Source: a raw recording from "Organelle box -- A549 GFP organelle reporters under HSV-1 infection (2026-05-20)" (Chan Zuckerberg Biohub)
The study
Live human A549 lung adenocarcinoma cells, each well carrying one of eight GFP-tagged organelle markers, are filmed uninfected or with mCherry-tagged herpes simplex virus 1 (HSV-1) at MOI 3, on a spinning-disk confocal.

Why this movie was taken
It is one of 16 infected fields (well B5) for the ribosome marker RPL36; 9 uninfected fields (well A5) are the control. The collection pairs organelle, label-free, virus and DNA images over time. Nobody chose this field for its content. Top left: GFP-RPL36, a maximum projection that may not span the whole cell depth. Top right: label-free phase reconstructed from brightfield, one plane. Bottom left: viral mCherry, which fills infected cells, one plane. Bottom right: Hoechst (DNA), one plane. Eight frames, at 0, 3, 6, 9, 12, 15, 18 and 21 h after virus was added; 0.349 µm per pixel. Cells can move, divide or detach unseen between frames. Fluorescence is shown with gamma 0.7 and fixed contrast, and the brightest parts can saturate. Bleaching, drift and focus are not corrected. Fields of one well may overlap and are not independent replicates.

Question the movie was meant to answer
Do the ribosome marker, cell shape, nuclei and viral signal change over 21 h after virus is added, and if so how and when?

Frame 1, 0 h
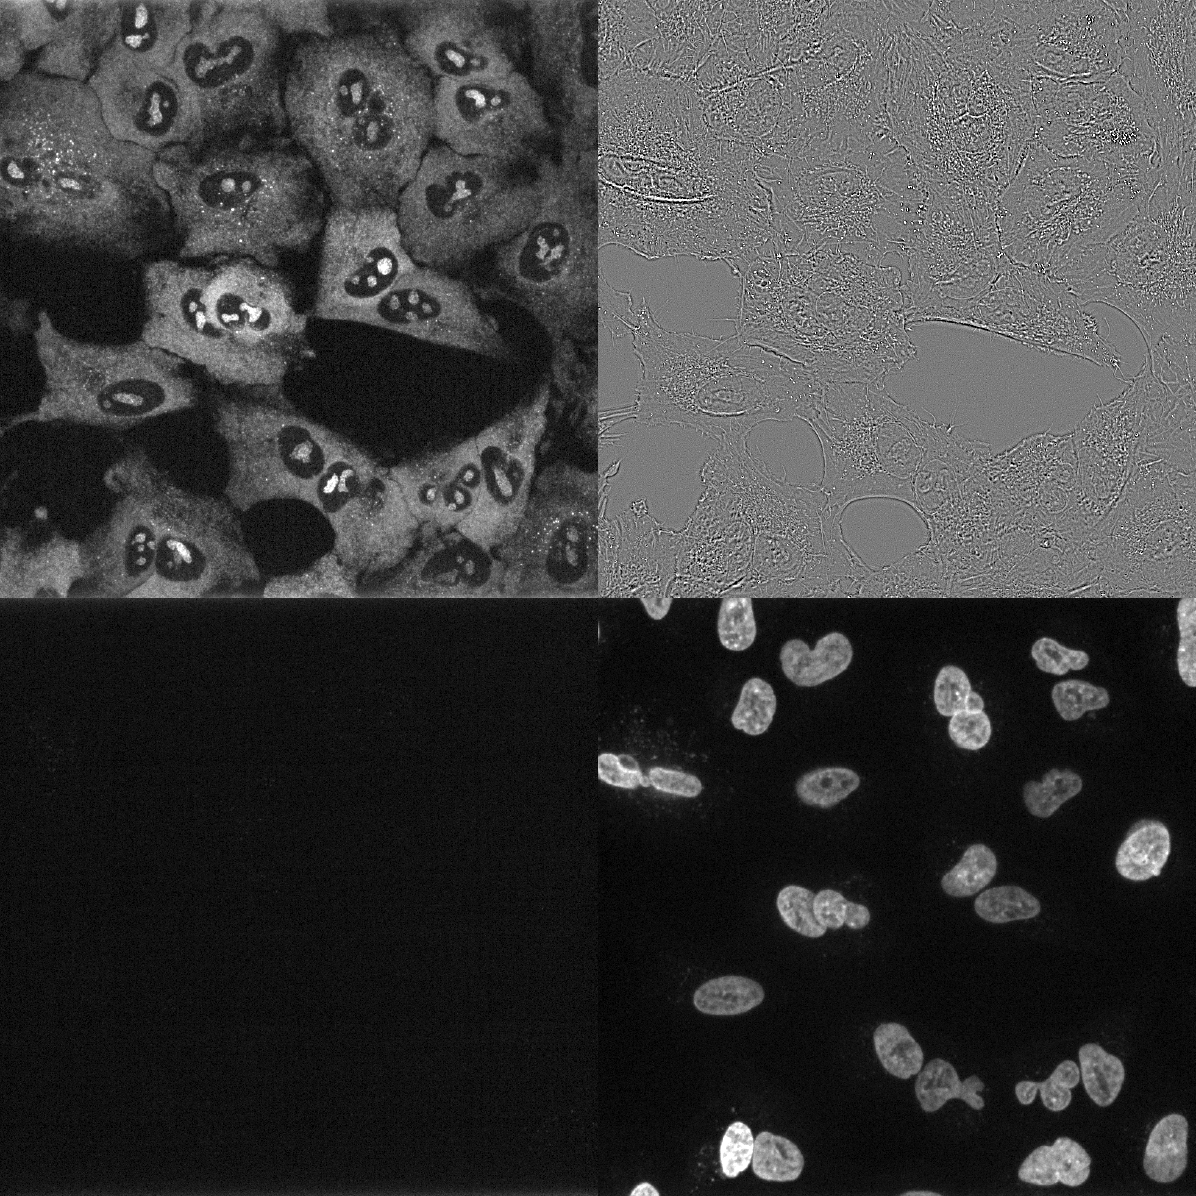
These A549 cells are making ribosomes, and GFP-RPL36 marks both ends of that assembly line. RPL36 is a large-subunit protein: it is translated in the cytoplasm, imported into the nucleus, built into pre-60S particles in nucleoli, then exported to work in translation. The frame fits this cycle: RPL36 is concentrated in one to several compact, often lobed nucleoli per nucleus, fills the cytoplasm diffusely, and is sparse in the nucleoplasm, as expected if free subunits pass through quickly. Cytoplasmic puncta in some cells, densest at the upper left, where Hoechst specks also occur, are probably lysosomal or autofluorescent material rather than ribosomes.

HSV-1 will test this system because it transcribes and replicates its DNA in the nucleus while depending entirely on host ribosomes. In other work, infection degrades host mRNA, pushes chromatin to the nuclear edge and remodels nucleoli.

For now the cells show no sign of infection. Viral mCherry is at background, as expected before viral gene expression. The cells are flat and spread, in a sheet with open gaps. Hoechst shows textured interphase chromatin, and several cells have paired, lobed or fragmented nuclei, so these irregularities precede any viral effect.

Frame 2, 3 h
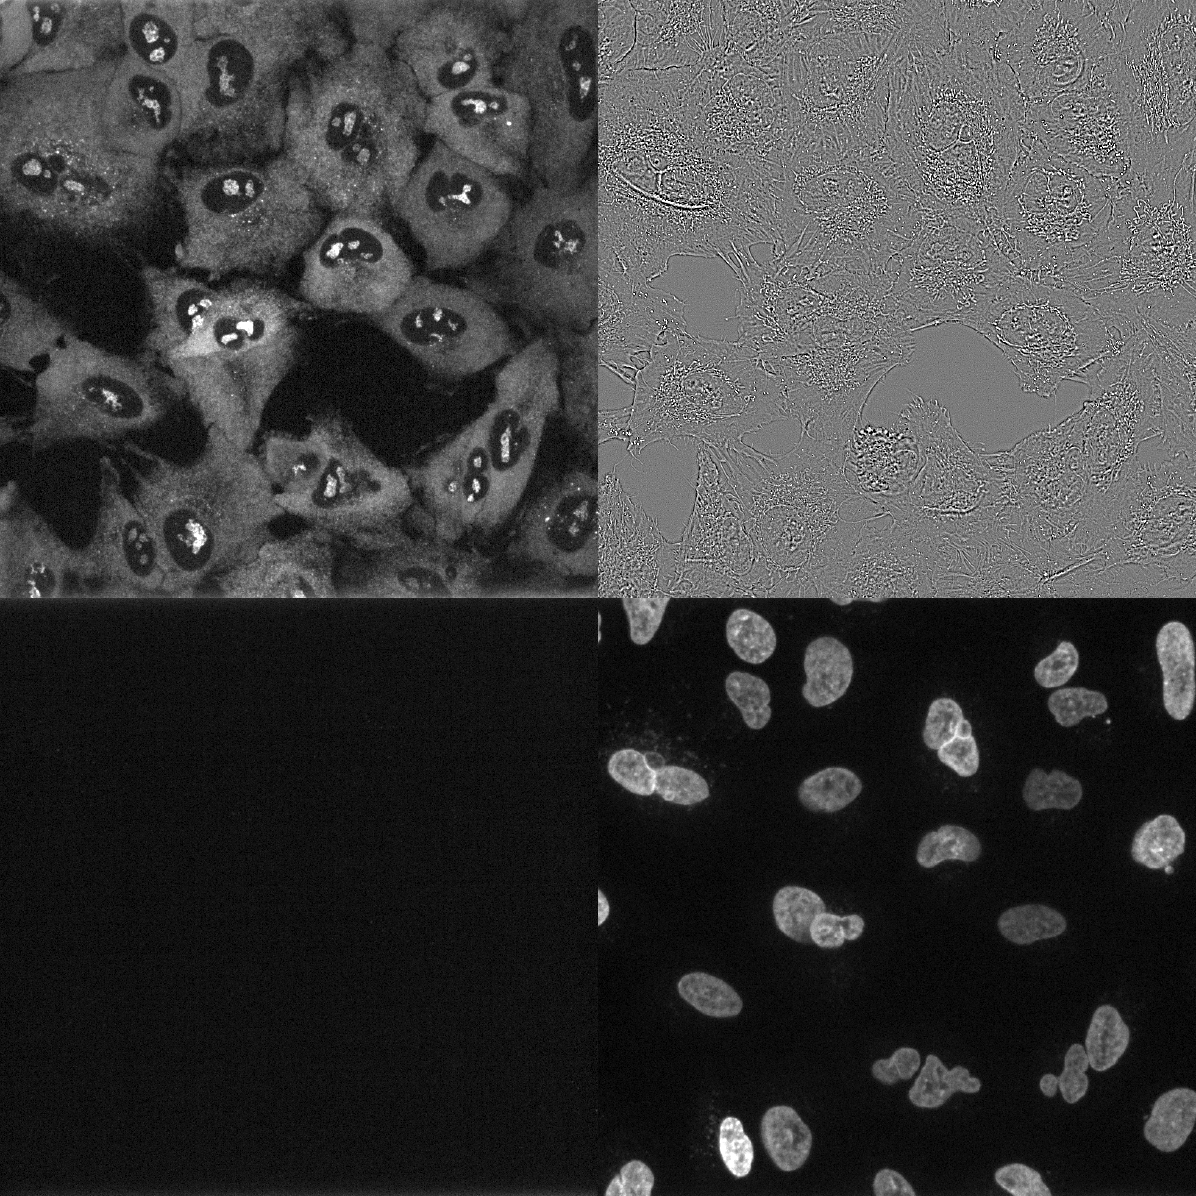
The cells are still moving normally and making ribosomes at 3 h, with no viral expression detectable, but their nucleoli are starting to change. Viral mCherry stays at background, so any virus that has entered has not yet made enough reporter to see. This fits the lag for entry, genome delivery and early transcription, but cannot show which cells are infected.

The sheet has rearranged without opening up: two neighbours bordering the central gap moved apart, and at its left edge a dimmer cell, lying partly under a strongly RPL36-positive cell with a bilobed nucleus, extended downward between the gaps. The cluster of nuclei there thus belongs to two overlapping cells. Nuclei reshape with their cells, one deeply notched nucleus becoming oval, which weakens any viral reading of irregular shape. One cell below the gap contracted, with dense granular contents and a smaller, bilobed nucleus; migration, stress or early rounding could each explain it.

RPL36 remains nucleolar and cytoplasmic, with a dark nucleoplasm. Several nucleoli look grainier and more ragged. Nucleoli in uninfected fields keep compact outlines and their size over the same interval, so early viral remodelling is the likelier reading, though modest at this point. Chromatin shows no new general margination, so large replication compartments are unlikely yet.

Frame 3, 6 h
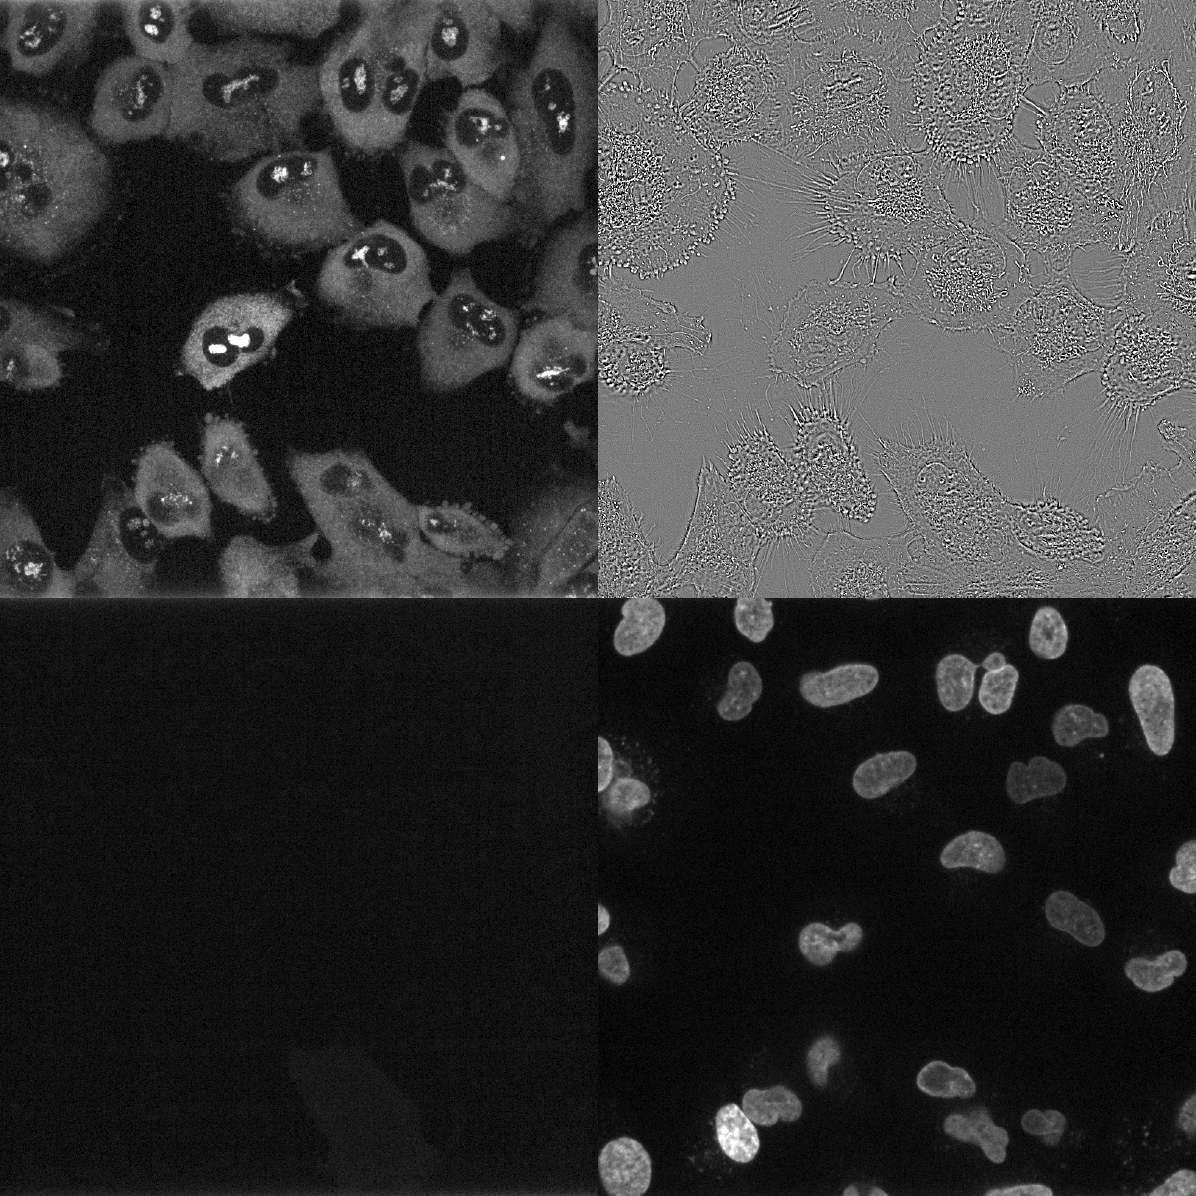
The infection has reached detectable viral gene expression in one cell, while the sheet as a whole is retracting and nucleoli are shrinking. Faint mCherry now fills a large cell below the gap. One of its nuclei has a smooth, Hoechst-poor interior with a bright rim, and RPL36 there is weak in the nucleolus with less contrast against the cytoplasm. These changes coinciding suggest a growing viral replication compartment pushing chromatin outward and disturbing the nucleolus, though one plane cannot prove it.

Most neighbours remain mCherry-negative with textured chromatin. Their nucleoli are still bright, but many have become small, granular or strand-like, and the median bright nucleolar area per nucleus is about half that at 0 h. Many cells have also pulled in their margins, so cell cover falls from about 80% to 60% of the field, leaving radial retraction fibres where adhesions held. Uninfected fields do neither: their cells keep filling gaps and keep compact nucleoli of constant size. Both changes are therefore probably early viral effects, acting before the reporter is visible. Hazier nuclei in the contracted cells probably reflect thicker cytoplasm projected over them. The strongly RPL36-positive cell now stands alone, its former overlapping neighbour having moved off; it was already the brightest at 0 h, so its signal is mainly high marker expression.

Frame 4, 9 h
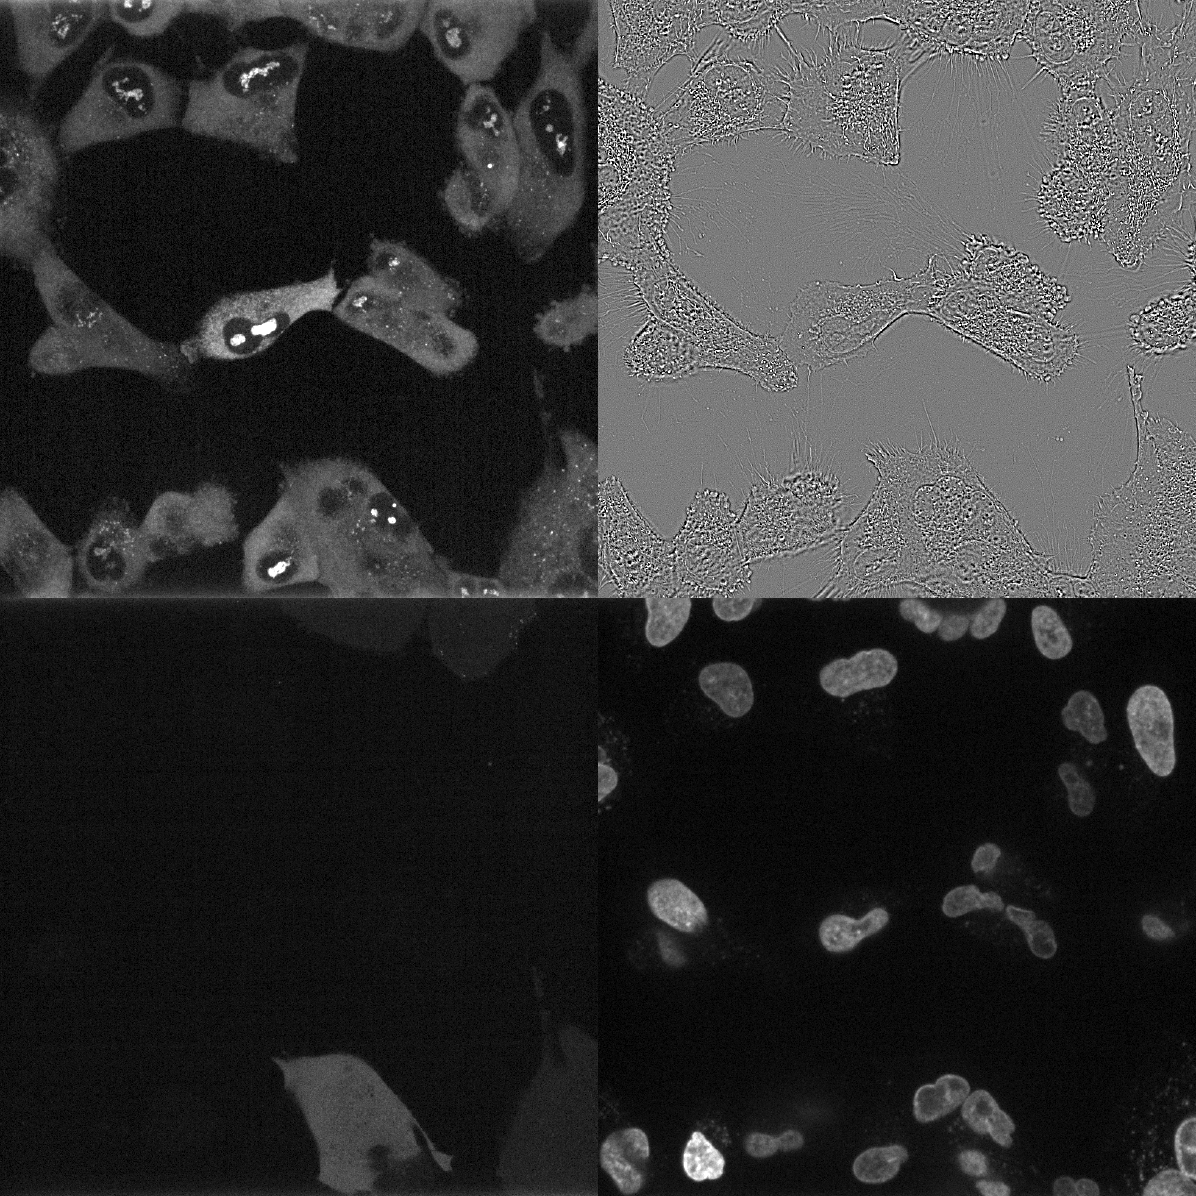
Viral gene expression is accelerating in the first infected cell and starting in others. That cell's mCherry has risen about ninefold, while faint signal now fills the multinucleate cell and its neighbour along the top edge and the large cell at the lower right. Two contracted cells, one at the left and one at the lower left, are just above background. Such staggered onset is normal for HSV-1: in other work, onset varied by more than 3 h between cells even at MOI 5, apparently mainly through virus-host interactions inside the nucleus rather than time of genome entry [PMC5671993].

The brightest cell supports the replication-compartment reading: its nuclei keep pale interiors with bright chromatin rims. RPL36 is nearly absent from one nucleus and collapsed into a few round spots in another, suggesting disrupted nucleolar assembly, though its cytoplasmic pool persists.

Retraction has outpaced the reporter, and cells now cover less than half the field. The cells along the central bridge have broken apart, leaving long retraction fibres and a small cluster with shrunken, pinched nuclei and weak nucleoli but no clear mCherry. Uninfected sheets are still closing their gaps at this time, which favours early infection over culture stress. The strongly RPL36-positive cell is mCherry-negative and has stretched toward the cluster without losing its bright nucleoli.

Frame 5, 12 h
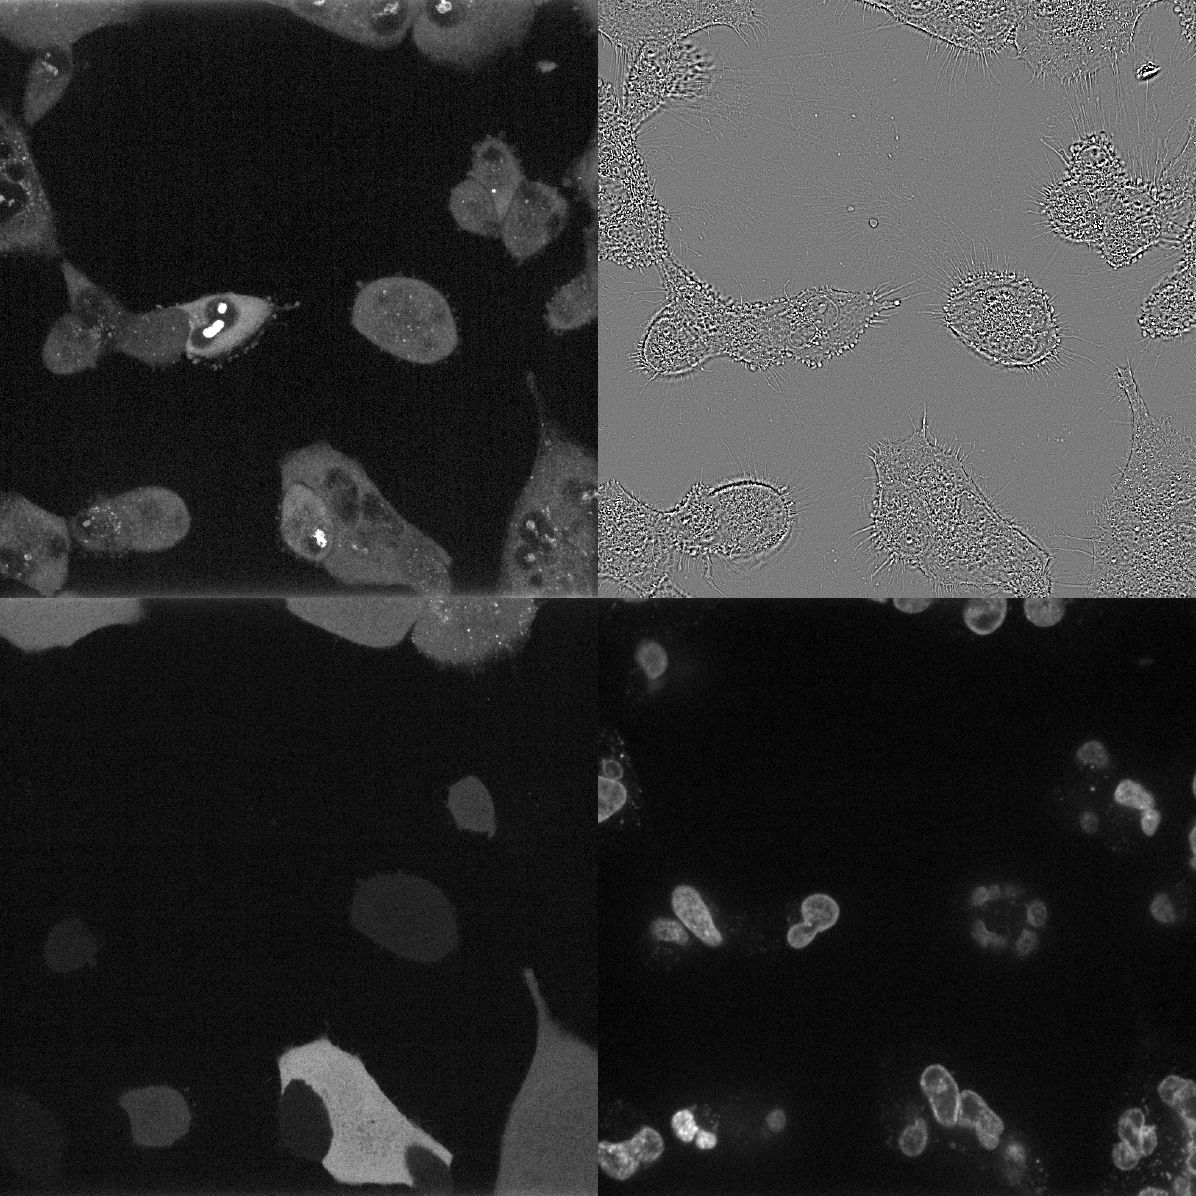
About three fifths of the remaining cells now express virus, and nucleolar RPL36 is fading where expression is strong. The first infected cell's mCherry has risen about threefold. Its Hoechst-rimmed nuclei are now RPL36-poor voids, having lost the round spots of 9 h, while its cytoplasmic RPL36 persists. New ribosome assembly is therefore probably failing while older ribosomes remain. In HSV-1-infected fibroblasts, assembly factors leave the nucleolus for virus-induced nuclear aggregates, large subunits become scarce in the nucleus, and much pre-existing RPL3 stays cytoplasmic [PMC12204162].

Two cells touching it have turned faintly and evenly mCherry-positive behind sharp borders. A fused cell would share its strong signal, so these have not merged with it. The left-hand one still has a bright nucleolus, so in this cell the reporter appeared before the nucleolus failed.

The contracted cluster, with no clear mCherry at 9 h, has become one smooth oval, faintly and evenly mCherry-positive, with no internal borders, a ring of small nuclear profiles and no distinct nucleoli. Virus-driven fusion is plausible, though lobed nuclei predate infection. Its late mCherry favours early infection over stress for its retraction.

Retraction continues elsewhere: two upper-left cells have left their positions, by withdrawal or detachment, and the right-hand group has compacted. The strongly RPL36-positive cell remains mCherry-negative with bright nucleoli but has also shortened.

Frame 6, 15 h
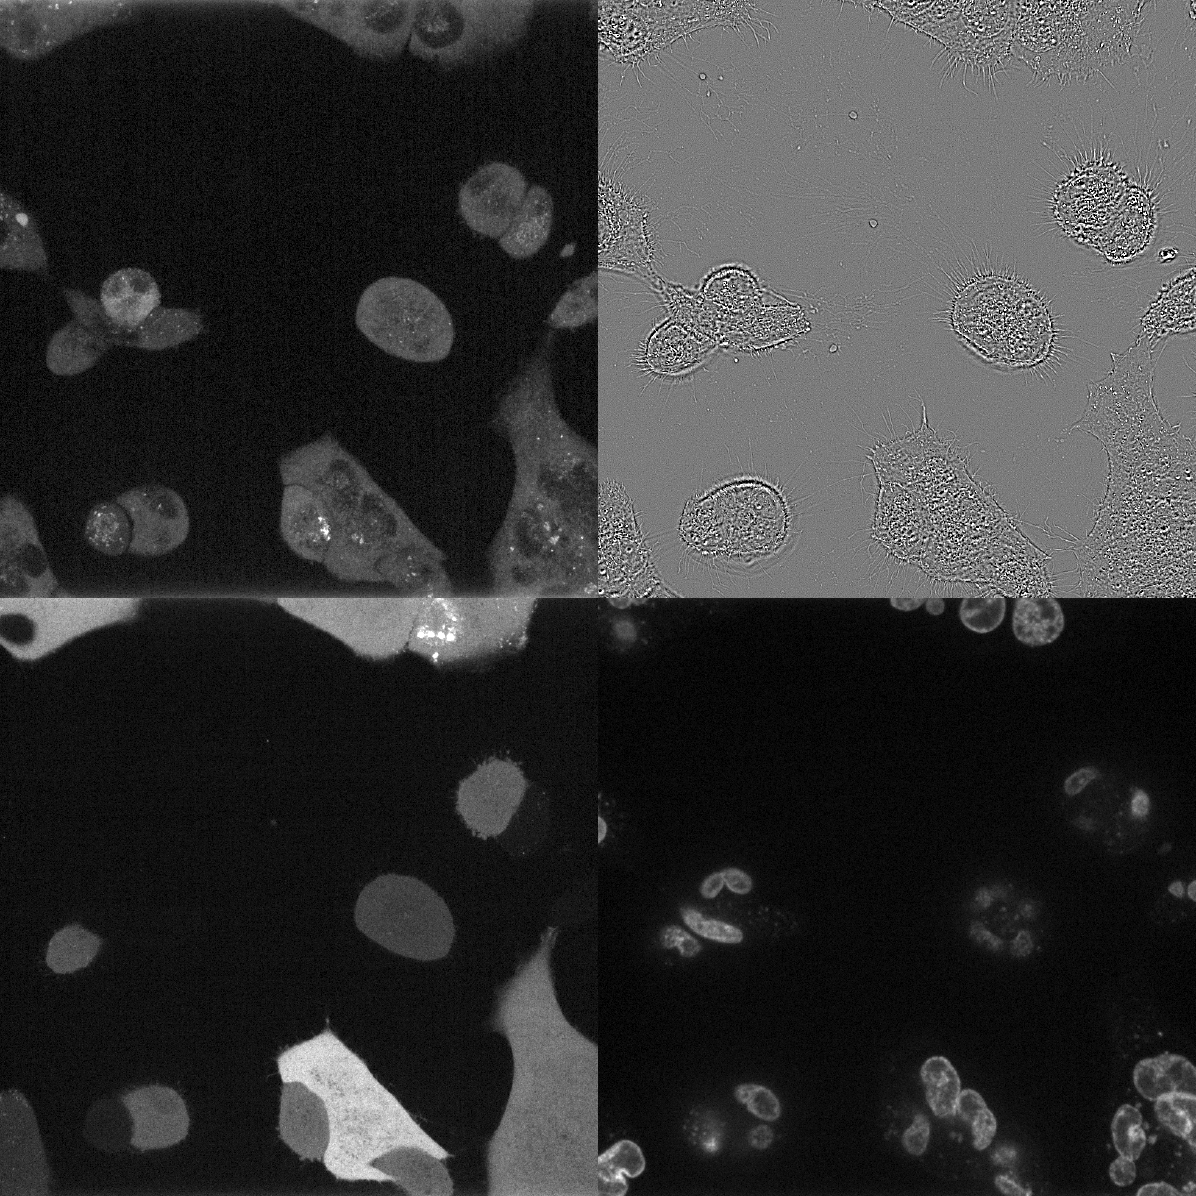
Nucleolar RPL36 is breaking up in the cells that held out longest, as viral expression spreads and rises. Beside the first infected cell, the left-hand neighbour, faintly positive at 12 h, has brightened strongly and its nucleolus has split into dimmer fragments. The other neighbour has risen too, and borders remain sharp, so each was probably infected separately, either late or by spread from next door. Faint mCherry newly fills the right-edge cell, one of the upper-right group and the smaller lower-left partner cell.

The strongly RPL36-positive cell has apparently retracted onto the left cluster and rounded up. Its compact nucleoli are gone and RPL36 is patchy, yet mCherry is undetectable. So nucleolar loss may precede the reporter here, the reverse of the left-hand neighbour, though rounding or stress could also contribute. Uninfected fields keep bright, compact nucleoli at this time, so marker bleaching does not explain the loss.

The top-edge cells brighten sharply in mCherry; one gains dense juxtanuclear mCherry clumps, possibly lysosomal, while its nucleolus dims and its chromatin becomes mottled with holes, as replication compartments would produce. The upper-right trio has compacted into two rounded bodies, by fusion or overlap. The lower-right infected cell has instead broadened, its nuclei swollen and rimmed, so infection does not always cause retraction.

